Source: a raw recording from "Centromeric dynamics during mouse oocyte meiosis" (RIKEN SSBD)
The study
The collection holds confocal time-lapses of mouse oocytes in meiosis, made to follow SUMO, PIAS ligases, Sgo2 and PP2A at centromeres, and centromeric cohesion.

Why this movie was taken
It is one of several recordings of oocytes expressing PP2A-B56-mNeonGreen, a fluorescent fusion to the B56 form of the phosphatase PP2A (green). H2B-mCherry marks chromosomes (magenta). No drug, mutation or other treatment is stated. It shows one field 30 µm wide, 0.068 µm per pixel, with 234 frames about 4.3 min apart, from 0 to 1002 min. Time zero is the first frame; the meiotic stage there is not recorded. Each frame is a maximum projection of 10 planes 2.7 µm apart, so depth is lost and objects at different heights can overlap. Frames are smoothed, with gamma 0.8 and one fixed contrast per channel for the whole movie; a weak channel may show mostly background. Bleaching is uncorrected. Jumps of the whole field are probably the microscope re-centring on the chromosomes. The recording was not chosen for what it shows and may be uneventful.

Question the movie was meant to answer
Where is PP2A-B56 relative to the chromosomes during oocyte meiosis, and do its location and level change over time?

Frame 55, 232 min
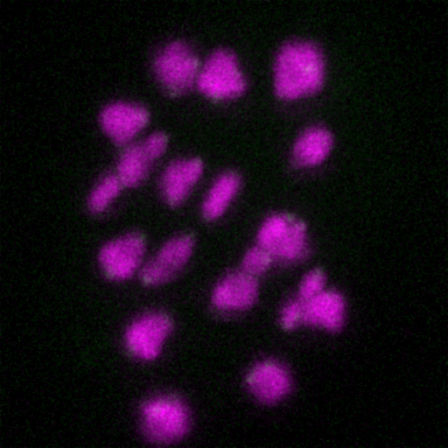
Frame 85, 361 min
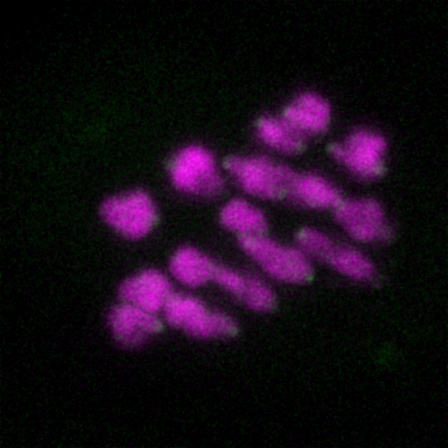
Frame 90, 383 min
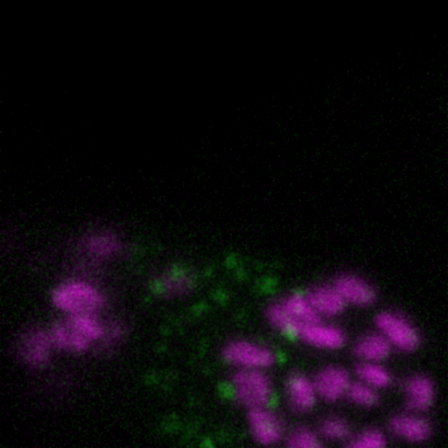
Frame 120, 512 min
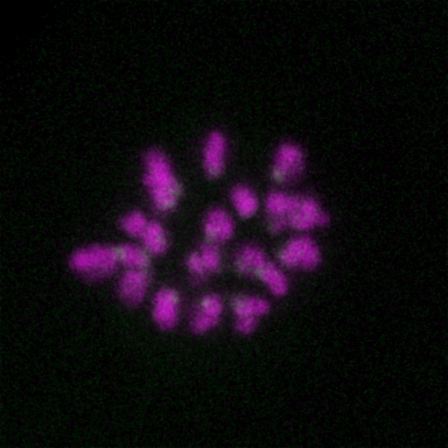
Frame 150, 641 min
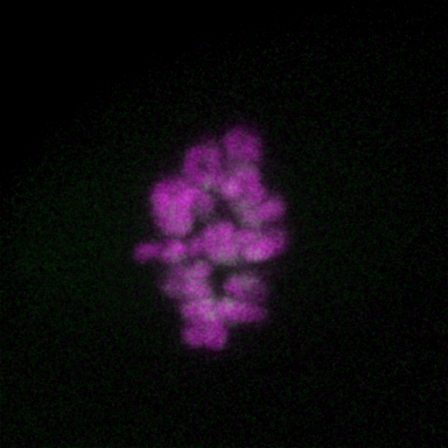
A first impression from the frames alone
A line of PP2A-B56 becomes a hollow disc or shell of about the same size, and it does not narrow. Seen: at 400 min (frame 94) PP2A-B56 forms a bent line roughly 7 µm long. At 426 min it is a rounded body about 6 µm across with a bright rim. At 456 min it is still about 6 µm across, with a darker centre and a thicker rim on the side away from the retained chromosomes. It is by far the brightest mNeonGreen structure in the movie and carries no H2B. Inference: the line's length matches the later diameter, so this may be a flat disc or ring first seen edge-on and then turning face-on, rather than a midzone still shrinking after about 400 min. The centre empties while the rim persists, so PP2A-B56 may move from a plate to a peripheral ring or cap, with one side favoured. Established elsewhere: mouse meiotic midbodies have a ring and cap, as cited in note 11. A large PP2A-B56 shell on this structure is not explained by the background and could act in cytokinesis or abscission. The notes say sibling oocytes show the same sequence, which argues against debris.

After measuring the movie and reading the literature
Phosphatase gathers on the midzone, then the midbody
In three of three mouse oocytes that could be followed, tagged PP2A-B56 gathered on the middle of the dividing spindle and was squeezed from about 15-17 to about 7.5 micrometres into one bright body between egg and polar body; whether that body turns or thickens, and whether its centre really empties, cannot be settled from flattened images.

What cannot be tested comes first. The movies are maximum projections of ten planes 2.7 µm apart, without tubulin, membrane or midbody marker and without a tag-alone control. Projection could produce both parts of the first reader's story: a disc looks like a line or a circle depending on tilt, and a body partly outside the stack can look hollow. Display saturation in most of frames 95-106 also limits intensity claims.

What is seen is firm. In L2 at 387 min, PP2A-B56 is a plate of puncta 15 µm wide between separating chromosome sets; by 400 min it is a line of 7-7.6 µm. Length then stays constant while the short axis opens until the body is nearly round. The first reader missed the preceding twofold narrowing. The plate, narrowing and persistent bright body occur in 3 of 3 usable oocytes: 17.0 to 7.6 µm in L12, 16.5 to 7.5 in L7. L5 lost its cell.

How the line becomes round is open. Constant length favours a turning disc, and L7 partly repeats this. Against it, L12 does not turn, integrated signal rises about fivefold in L2, and projected distance to the chromosomes does not fall as the body opens (rho 0.38, n=11; L7 0.10, n=24). I put turning as the main cause at about 50%.

The emptying is probably, not certainly, a depth effect. In L2 the centre loses 87% of its signal in one interval, the rim about a third, and the body vanishes three frames later inside the field with H2B unchanged, as its projected distance to the chromosomes shrinks. A similar dimming at frame 93 reversed. L7 shows the same centre/rim inversion while dimming, over several frames, which could be the same loss or a real late change; L12 does not show it. The thick side is not stable. A U-shaped cup convex to the polar body is clear only in L12.

The source paper was not found. B56 with its PP2A partners is already known on the HeLa midbody (PMC5586252), and mouse meiotic midbodies have an MKLP1 ring and cap (PMC10654508). What is left as new is the live sequence for PP2A-B56 in oocyte meiosis I. Mechanism and function are untested. The next steps are the raw z-stacks for frames 90-110 and co-imaging with MKLP1.

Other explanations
1) True relocation from plate to peripheral ring (about 25%). For: rim brighter than centre at 101 and 107-108 in L2; centre/rim inversion during dimming in L7. Against: centre brighter than rim at 103-106 in L2; L12 keeps centre/rim at 1.5-2.2 while visible; in L2 the change takes one interval and the body then vanishes.
2) Thickening or inflation of the plate rather than turning (about 35% as main cause). For: rising integrated signal and failure of the distance test. Against: L12 stays about 3-4 µm thick for over an hour and L7 near 3.4-4.5 µm for long stretches.
3) Frame 94 'line' is a depth-truncated part of a thicker body (about 15%). For: frame 93 is almost dark and frame 94 has low signal. Against: frame 92 is already a thin row, as is L12 edge-on.
4) Debris or unrelated vesicle (about 2%): against, it follows midzone puncta in 3 of 3 usable oocytes.
5) Tag trapped in a dense midbody or overexpression (about 10%): no control; early discrete puncta argue against but do not exclude it.
6) Bleaching as cause of the 107 loss (about 1%): H2B stable, centromere green 45 to 52.
7) A cup or cap rather than a disc: a U convex to the polar body is clear in 1 of 3 (L12, frames 111-115). L7 has a faint dome away from its bright line at 102-103, then a four-cornered form at 107-110; L12 later becomes wavy. These go against a stable simple cup.

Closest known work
Nearest: PMC5586252 (opened). PP2A catalytic, A and B'gamma1 (B56) subunits lie at the dark zone and bulge of the HeLa midbody, like Cyk4. Same: B56 on the midbody. Differs: fixed mitotic human cells, no time course. Left as new: live midzone-to-midbody sequence in mouse oocyte meiosis I.
PMC10654508 (opened). MKLP1-GFP in mouse oocytes loads on the anaphase I midzone, forms a ring and a cap bulging to the polar body, and the cap is lost by late telophase I. Same: cell, stage, structure. Differs: PP2A was among the search words and no passage on it was returned.
PMC7108865 (opened). Cites Bastos 2014 for KIF4A-PP2A-B56 regulating the anaphase central spindle. Differs: biochemistry and mitotic cells. Bastos 2014 (PMC4274259) could not be opened.
PMC7072534 (opened). Review of PP2A-B56 in mouse oocyte meiosis I; the passages returned concern anaphase onset and centromeres, with no midzone or midbody pool.

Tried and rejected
Against my own reading: the distance-versus-aspect test did not support turning with the spindle axis, so that probability was lowered from 70% to 50%; L7's centre/rim inversion during dimming contradicts my earlier statement that the hollowing is not repeated, so z-truncation was lowered from 80% to 65%. Dropped: any statement on centromere signal strength relative to the midbody, and a general cup claim (clear in 1 of 3).
Rejected: progressive emptying, a stable thick side, duplicate frames, bleaching. L5 is unusable. The value 255 on H2B at frame 105 in a check is overlap with the green body and was not used. A check segmented only clusters of puncta at the earliest frames, so plate widths come from a check, which merges puncta; its L2 frame 90 (9.6 µm) covers only part of the plate. L7 frames 145-152 in a check are too faint for reliable shape, and some distances jump because the chromosomes fragment.

